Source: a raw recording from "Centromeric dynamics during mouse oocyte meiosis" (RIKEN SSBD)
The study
Confocal time-lapses of mouse oocytes, on SUMO, PIAS ligases, Sgo2 and PP2A at centromeres, and on centromeric cohesion.

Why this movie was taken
The oocyte expresses mNeonGreen-PIAS(dn)-Rec8f-CENP-C, a dominant-negative PIAS tethered to kinetochores through what is, by its name, a cleavable Rec8 fragment. Sister movies use a version named non-cleavable (nc); the set was presumably made to compare the two. Left panel: fluorescence, a maximum projection of 10 planes 2.6 µm apart; green is mNeonGreen on the fusion, magenta is H2B-mCherry (chromosomes). Right panel: transmitted light, middle plane only. The field is 30 µm, 0.119 µm per pixel. There are 145 frames, about 5.58 min apart, from 0 to 803.1 min; 2 are missing and black. The stage at the first frame and any treatment times are not recorded. Jumps of the whole field are probably microscope re-centring. Images are smoothed, gamma 0.8, with one fixed contrast per channel, so a weak channel can show mostly background; bleaching is uncorrected.

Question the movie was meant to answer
Where and when is the green fusion seen, and how do the chromosomes behave over the recording?

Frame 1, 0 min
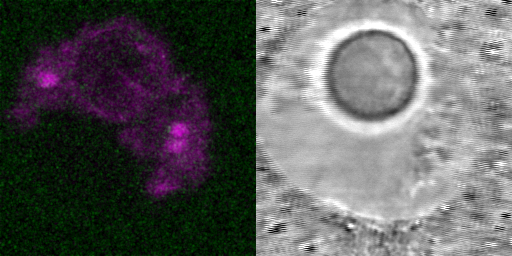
The oocyte is in prophase I, with an intact nucleus (germinal vesicle), so it is either still arrested or only about to resume meiosis. A smooth-edged nucleus about 25 µm across excludes the granular cytoplasm and holds one spherical nucleolus about 10–11 µm wide. H2B-mCherry shows uncondensed chromatin, draped as a thin shell over the nucleolus and reaching out from it as two lobes. Its few dense foci are probably chromocentres, where pericentromeric heterochromatin from several chromosomes clusters.

When arrest lifts, mouse oocytes normally break down this nucleus, condense 20 bivalents and align them on a spindle over several hours. Separase then cleaves Rec8 cohesin along the arms, separating homologues into egg and polar body, while Sgo2 and PP2A protect centromeric Rec8 so that sister chromatids stay paired until meiosis II.

PIAS ligases attach SUMO to target proteins. Here CENP-C should carry dominant-negative PIAS to kinetochores, presumably blocking SUMOylation there, and the Rec8 fragment should let separase release it at anaphase I. The experiment can therefore ask whether centromeric cohesion depends on kinetochore PIAS activity, and when.

The fusion forms no convincing foci yet: mNeonGreen is near background, with at most a faint speck beside one chromocentre. It may be scarce, or kinetochores may not yet have concentrated it.

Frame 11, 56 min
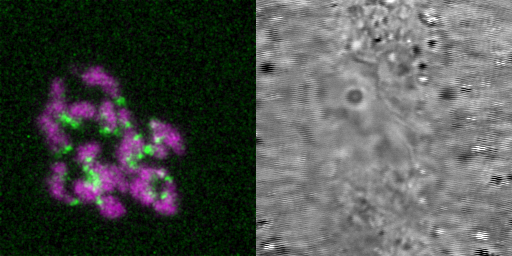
The oocyte resumes meiosis: its nuclear envelope breaks down between 28 and 33 min, when the smooth nuclear boundary disappears and the large nucleolus shrinks to a small remnant. Rising Cdk1–cyclin B activity normally drives this, so the oocyte had probably already left arrest at 0 min.

Condensation starts before breakdown. By 28 min the chromatin shell is splitting into strands and clumps while the nucleolus is still there. Breakdown itself draws the chromatin together, its longest extent falling from about 26 to 20 µm between 28 and 39 min and then holding at 20–21 µm. H2B brightens as thick bodies form, probably condensing bivalents. They overlap too much to count and show no metaphase alignment.

The fusion has no clear foci at 33 min, forms them by 39 min and is much brighter by 56 min. Many lie at chromosome edges or ends, as expected for kinetochores on telocentric mouse chromosomes. CENP-C is therefore probably delivering PIAS(dn) there well before anaphase. In a sister recording whose nucleus breaks down about 25 min later, foci also appear at the next time point, so their onset seems tied to breakdown. Better access or Cdk1-promoted binding would fit this more easily than steady synthesis alone, though the frames cannot separate them.

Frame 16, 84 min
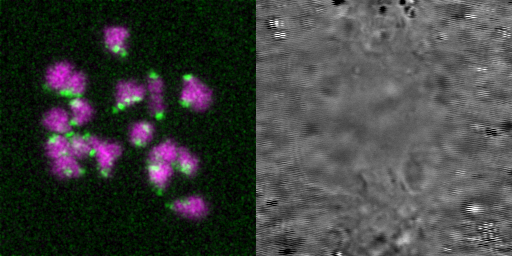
The oocyte moves into early prometaphase I, resolving its tangled chromosomes into separate compact bodies. H2B shows curved, overlapping strands shortening into rounded masses, mostly about 3 µm across, with clear gaps between them by 67–73 min. Condensin-driven compaction probably explains this, and they are likely bivalents, although several still overlap, so 20 cannot be counted.

The group also opens out, its longest extent growing from about 21 to 25 µm. Many outer bivalents carry their fusion foci on the side facing the group's centre. In other mouse oocytes, a microtubule ball pushes chromosomes to its surface; the granule-poor region here would fit that, but microtubules are unlabelled.

One thin, faint bivalent, about 5 µm long, has a focus at each end by 73 min and again at 84 min, as if its homologous kinetochores were being pulled apart. No metaphase plate has formed. The fusion stays bright at kinetochores, as expected before separase activation.

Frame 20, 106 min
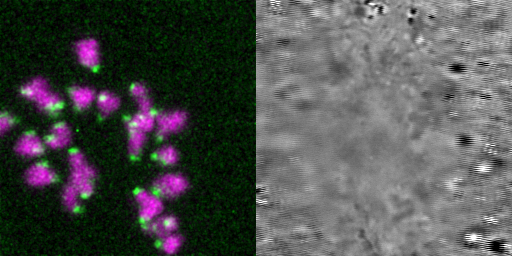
The oocyte continues early prometaphase I, clearing its bivalents from the middle of the group and spreading them into an open, roughly horseshoe-shaped arc. The bivalent that lay near the centre at 84 min appears to join a neighbouring cluster by 89 min. The other clumps then loosen, mostly from 95 min on, and the group's longest extent grows from about 25 to 28 µm. Some 18–20 bodies can now be picked out, close to the expected 20, though overlaps remain and one is partly outside the field.

Many kinetochores marked by the fusion still face the cleared middle. In other mouse oocytes, microtubules and kinesins move chromosomes outward on the forming spindle into a "prometaphase belt"; this may be its start, but a projection cannot show the depth.

The thin bivalent stays about 4–5 µm long without progressive stretching, so its ends are probably under tension but still held by arm cohesion and crossovers. The fusion stays at kinetochores, with no sign of release.

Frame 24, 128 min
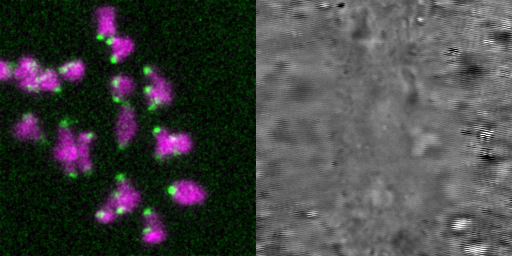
The oocyte keeps reshuffling its bivalents in prometaphase I, and individual ones now seem to be trying attachments independently. The elongated bivalent pulls clear of its neighbours by 112 min, overlaps them again at 117 min, then lies alone in the formerly cleared middle by 123–128 min. It keeps a kinetochore at each end, about 5 µm apart, so opposing pull is likely while cohesion and crossovers hold. A curved bivalent nearby shortens by 128 min, and two stretched ones on the far side change from end-to-end to side-by-side.

Three other bivalents join the middle one in a loose file along its long axis. This may hint at a spindle axis, but others still turn their kinetochores inward and no plate forms. In other mouse oocytes, biorientation takes hours of repeated attachment and correction, which would fit this mix of stretching and recoil.

The fusion stays at kinetochores. The middle bivalent's foci dim at 128 min, but coarse focal sampling could explain that, so this is not evidence of release.

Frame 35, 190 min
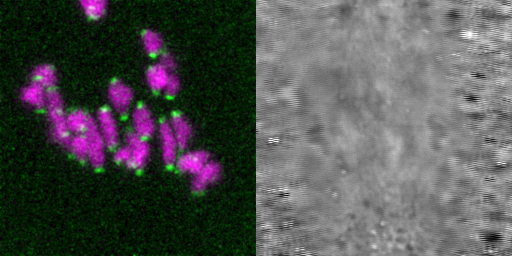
The oocyte is biorienting its bivalents and starting to gather them into a plate, so a bipolar spindle has probably organised, though microtubules are unlabelled. By 151–156 min more bivalents are elongated, with the fusion marking a kinetochore at each end. By 167 min several lie side by side along one shared axis, about 4–6 µm long, supporting the spindle axis suggested at 128 min. Cohesion and crossovers probably resist the opposing pull.

Gathering is clearest after 167 min: the open ring closes into an oblique band across that axis by 190 min. It is still ragged, with a few bivalents off to one side and another partly outside the field. At 178 min, stragglers at opposite ends carried their foci facing the group, as expected for bivalents not yet bioriented; one has apparently rejoined by 190 min.

The fusion remains at kinetochores. The middle bivalent's foci are bright again at 139 min, so their dimming was not release.

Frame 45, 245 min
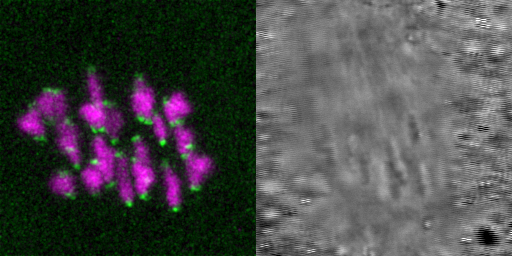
The oocyte now holds most of its bivalents under tension along a common axis but still has not brought them to one metaphase plate. The ragged band of 190 min has loosened: by 229–245 min the bivalents lie in two or three staggered tiers, spread over about 16 µm along the axis.

Many are elongated, roughly 4–6 µm, with the fusion marking a kinetochore at each end. Granule-poor cytoplasm with fine streaks parallel to them at 245 min supports a bipolar spindle, though some streaks are probably the chromosomes themselves.

Congression is still bringing in outliers. The bivalent that strayed toward one pole side at 201–206 min is back beside the group by 229 min, and the one at the opposite side approaches from 229 min and has apparently joined by 245 min. Some rounded bivalents carry foci mainly on one side, so they may be mono-oriented or tilted.

The fusion stays at kinetochores and no homologues separate, consistent with separase still being inactive.

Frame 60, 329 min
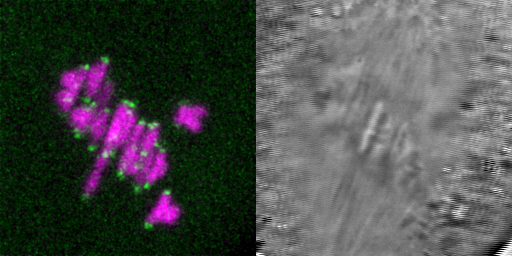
The oocyte is now pulling most of its bivalents into a ragged metaphase plate, by repeated loss and recovery rather than steady congression. One bivalent strays poleward by 273 min, is still apart at 290 min, and has apparently rejoined by 301 min. By 329 min most form an oblique band about 17 µm long. Its elongated members lie parallel with the fusion at both ends, indicating biorientation. One slender bivalent still projects toward one pole, and two others lie off the band on opposite pole sides, so alignment is incomplete.

Fine streaks now extend well beyond the chromosomes along their shared axis, strengthening the case for a bipolar spindle. That axis turns by roughly 40°, mostly after 301 min, and the bivalents turn with it; the spindle may have rotated, or the whole oocyte rolled.

The fusion stays at kinetochores and homologues remain joined, so there is still no sign of separase activity. In other oocytes, unattached kinetochores can sustain checkpoint signalling that delays anaphase; the stragglers might do so here.

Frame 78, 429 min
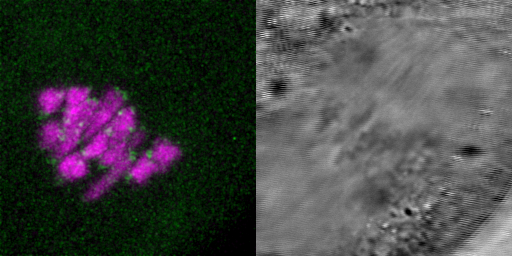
The oocyte has been tightening its metaphase plate but cannot hold it. At 396 min most bivalents form a compact band, about 6 µm thick, with kinetochores along its two faces, as expected when opposing spindle forces balance. By 429 min the group is looser, its projected area about a quarter larger, with rounded bodies off the band; tilting of the spindle could add to this.

The outlier on one pole side stays out through 396 min, nears the band's edge by 413 min, is apart again at 418–424 min and touches the group at 429 min. The one beyond the other end joins by about 363–379 min, though later overlaps blur its identity. A slender bivalent still projects poleward, so some attachments probably remain unbalanced. The spindle streaks and bivalents turn together by roughly another 20°, mostly by 351 min.

The fusion foci dim gradually from about 390 min, and by 413–429 min the strongest are about a third weaker than at 340–390 min. Non-cleavable sister recordings fade in the same way before anaphase, so this probably reflects bleaching or slow loss of the fusion rather than cleavage. Parallel elongated bivalents persist and no two homologue sets move apart, so separase activation is not shown.

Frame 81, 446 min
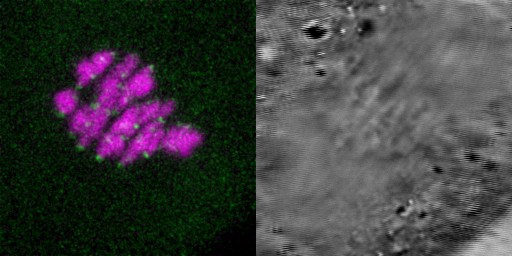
The oocyte keeps its bivalents under tension on one stable axis but does not restore the plate it briefly held at 396 min. Most are still elongated and parallel, many with the fusion at their ends, yet they remain staggered in roughly two tiers, about 11–12 µm deep along the spindle axis. The bivalents shift against their neighbours from frame to frame. The slender one that projected poleward appears to draw back toward the group's edge by 441–446 min, though overlap makes its identity uncertain. A rounded body stays beside the group on one side, perhaps a bivalent seen end-on or one with unbalanced attachments. This suggests bipolar pulling without equal forces across all bivalents, as ongoing attachment correction would produce.

The fusion foci are only marginally brighter at 435–446 min than at 413–429 min and do not regain their strength of 340–390 min, so the gradual fade persists. They remain clear points at bivalent ends, especially along one pole-facing edge, so kinetochores still hold the fusion. Homologues stay joined, with no sign of anaphase.

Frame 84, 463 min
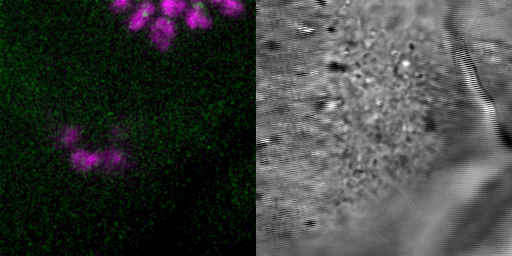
The oocyte enters anaphase I, so separase has probably been activated and has cut Rec8 along the chromosome arms, freeing the crossovers that held homologues together. The switch is abrupt: at 452 min most bivalents are still joined, with one projecting poleward, but by 457 min two chromosome sets lie on opposite sides of a clearing. A few thin, stretched bodies still span it, probably the last homologues to part. By 463 min the sets are at least 15 µm apart, and no chromosome is visible between them, though one set is cropped and the other dim, probably partly below or above the imaged planes. No polar body can be identified yet.

Anaphase began without a tight plate, so the misaligned bivalents did not block it at this point. In mouse oocytes, the checkpoint is known to respond only weakly to a few misaligned bivalents (PMC3898714).

The fusion's strongest foci are slightly weaker at 457 min, continuing their slow fade, but they are not clearly fewer, and several remain on the better-seen set at 463 min. Foci in non-cleavable sister recordings also dim around anaphase, as chromosomes move through the imaged depth. The dimming therefore does not yet show separase release. Some separated bodies look two-lobed, fitting paired sister chromatids, but cohesion is not resolved.

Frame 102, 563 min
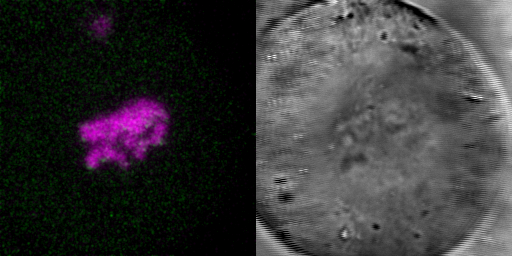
The oocyte passes through late anaphase I and pinches off what is very probably its first polar body. At 468 min both chromosome sets are in view and a cleavage furrow cuts in between them. By 474 min the boundary crosses much of the gap: the followed set lies in the rounded lobe, and the other remains on the side of the larger granular cytoplasm and leaves the field. The separate bodies of the followed set have merged into a rounded mass, ring-like by 480 min and about 12 µm across. By 563 min the surrounding outline is nearly a full circle about 29 µm wide, far smaller than a normal mouse oocyte.

The ring turns edge-on between 496 and 547 min, becoming a band about 13 µm long, then loosens into a ragged clump. This could resemble a metaphase plate, but no spindle or individual chromosomes are resolved. A faint body about 13 µm from the group's centre at 563 min may be a stray chromosome.

The fusion is not lost at once. Foci on the followed set at 468 min are about as strong as at 457 min. Weaker, patchy signal stays on the chromosomes until about 541 min, then falls to faint specks by 552–563 min while H2B stays bright. Slow release after separase cleavage would fit, but bleaching and the earlier fade may contribute.

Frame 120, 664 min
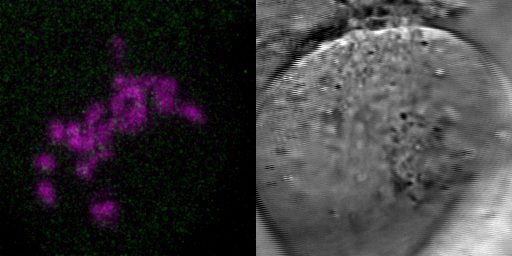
The separated chromosomes do not settle into a stable array and instead open out through the cell, mostly between 563 and 597 min. H2B shows the clump spreading from about 12 µm to 23 µm long, then staying near that spread while its members shift. They remain separate, compact bodies and form no nucleus, as expected if meiosis skips interphase. No metaphase plate forms. A two-lobed body apart from the group at 574 min is gone by 586 min, probably out of the imaged depth. From about 602 min a thin chromatin strand points from the group toward the neighbouring cell, reaching about 4 µm by 653–664 min.

The granular cell now seen pressing against this one, with a sharp boundary between them, supports a completed division. This cell is about 30 µm wide where in view, as expected for the polar body. The opening comes about two hours after anaphase. In a sister recording the oocyte's own set opens at a similar delay before forming an ordered array, so this may be ordinary entry into meiosis II without a working spindle. Loss of centromeric cohesion could also contribute, but roughly 15–20 overlapping bodies cannot distinguish sister pairs from single chromatids.

The fusion shows no convincing kinetochore foci. H2B also dims from 574 to 597 min, so bleaching or a poorer imaging depth may explain this as well as release does.

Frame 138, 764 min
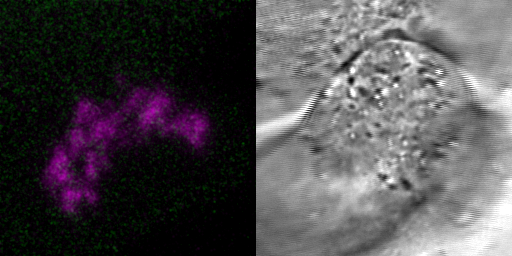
The separated chromosomes stop scattering and partly regroup, but they form neither a metaphase plate nor a nucleus. H2B shows outlying bodies joining the main group: the most distant one closes its gap between 714 and 731 min, and by 764 min the group is one curved mass about 20 µm long. The thin chromatin strand pointing toward the neighbouring cell lengthens to about 6 µm by 697–708 min, then shortens from 719 min to a faint speck by 753 min. It may be a stretched chromosome that was drawn back, or one leaving the imaged depth.

Without resolved spindle fibres, the gathering could reflect weak microtubule pulling or simply a shrinking cell. The cell outline narrows after 697 min to a dome, with coarser granules inside. This would fit a polar body beginning to degenerate, but a changing focal section is equally possible. Blurrier chromosome edges could likewise mean clumping, early decondensation or defocus.

The fusion has not visibly returned to kinetochores. Sister cohesion remains unreadable.

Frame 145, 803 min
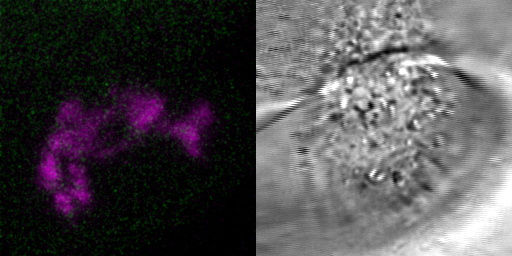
The separated chromosomes hold their loose, curved arrangement to the end of the recording, about 340 min after anaphase, so no working metaphase II spindle or nucleus has formed here. H2B stays in lumpy masses spread over roughly 20 µm. They rearrange only slowly: the middle thins until a small gap opens by 798–803 min, edged by a faint chromatin strand, and the group at one end draws slightly apart. Further regrouping has therefore stalled. Blurred edges still cannot separate clumping from early decondensation, or sister pairs from single chromatids.

The cell's dome broadens and flattens against its granular neighbour, which argues against steady shrinkage or degeneration. Pressure from the neighbour or a changing section could explain this.

Faint fusion specks on some chromosomes are near noise, no brighter or more frequent than during the previous two hours, and do not persist as kinetochore foci, so there is no evidence that the fusion returns. In two of three non-cleavable sister recordings, clear foci last to the end, which favours some release here. However, one cleavable sister also keeps foci and one non-cleavable sister nearly loses them, so separase release remains unproven.

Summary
Meiosis I separates homologues that arm cohesion and crossovers hold together, so spindle tension can build until separase cuts Rec8. This oocyte's nucleus breaks down at 28–33 min, as chromatin condenses, and the fusion appears at kinetochores by 39 min. By 67–84 min, H2B marks compact bodies, probably bivalents, which open into an arc by 106 min. From 151 min more of them stretch between opposite kinetochores, and parallel streaks later support a bipolar spindle. Alignment remains unstable: a ragged plate at 329 min, a tighter one at 396 min, looser again by 429 min. Homologues separate at 452–463 min, about 7 h after nuclear breakdown, when separase presumably acts. A furrow cuts between the sets at 468–474 min, leaving the followed set in what is very probably the first polar body, where it merges into a ring by 480 min. Its chromosomes scatter at 563–597 min and partly regroup by 764 min, but form no stable plate or nucleus by 803 min.

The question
The movie answers this partly. It clearly places the fusion: no convincing foci at 0–33 min, then foci at chromosome edges and ends from 39 min to anaphase, as at 128 and 329 min. The foci fade gradually from about 390 min, drop little at 457–468 min, persist weakly to about 541 min, and are specks by 563 min that do not convincingly return. Slow separase release would fit, but so would bleaching, depth and loss of the oocyte's own set from view. The sister recordings do not settle it: non-cleavable foci also dim around anaphase, and although two of three non-cleavable oocytes keep clear foci to the end, one nearly loses them, while one of two cleavable oocytes keeps them. Chromosome behaviour is clear through anaphase I, with homologues joined until 452 min. Afterwards, overlapping bodies at 563–803 min cannot show whether sister centromeres stay together.

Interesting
1. Anaphase starts without a tight plate, with a bivalent still projecting poleward at 452 min. The oocyte checkpoint responds weakly to a few misaligned bivalents (PMC3898714), or kinetochore PIAS(dn) may weaken correction or signalling. The event is fairly certain; the cause is not. Image Mad2 and securin beside untethered PIAS(dn) and CENP-C-only controls, and count aneuploid eggs.

2. The separated chromosomes scatter at 563–597 min, about two hours after anaphase, and send a strand toward the neighbouring cell that grows to about 6 µm by 708 min. Normal opening at meiosis II entry without a working spindle, or premature loss of sister cohesion, could explain the scattering; in a sister recording the egg's own set opens at a similar delay. Scattering is clear, and the cell is very probably the polar body. Image both cells whole with a microtubule label, then count sister pairs and single chromatids in spreads.

3. Kinetochore foci appear within about 10 min of nuclear breakdown and brighten by 56 min. In a sister oocyte that breaks down about 25 min later, they again appear at the next time point, so onset follows breakdown rather than recording time. Cdk1 may promote CENP-C binding, or the fusion may simply gain access. The timing is clear, the mechanism unknown. Hold oocytes in prophase until expression plateaus, then release them with or without Cdk1 inhibition, measuring foci and total signal.

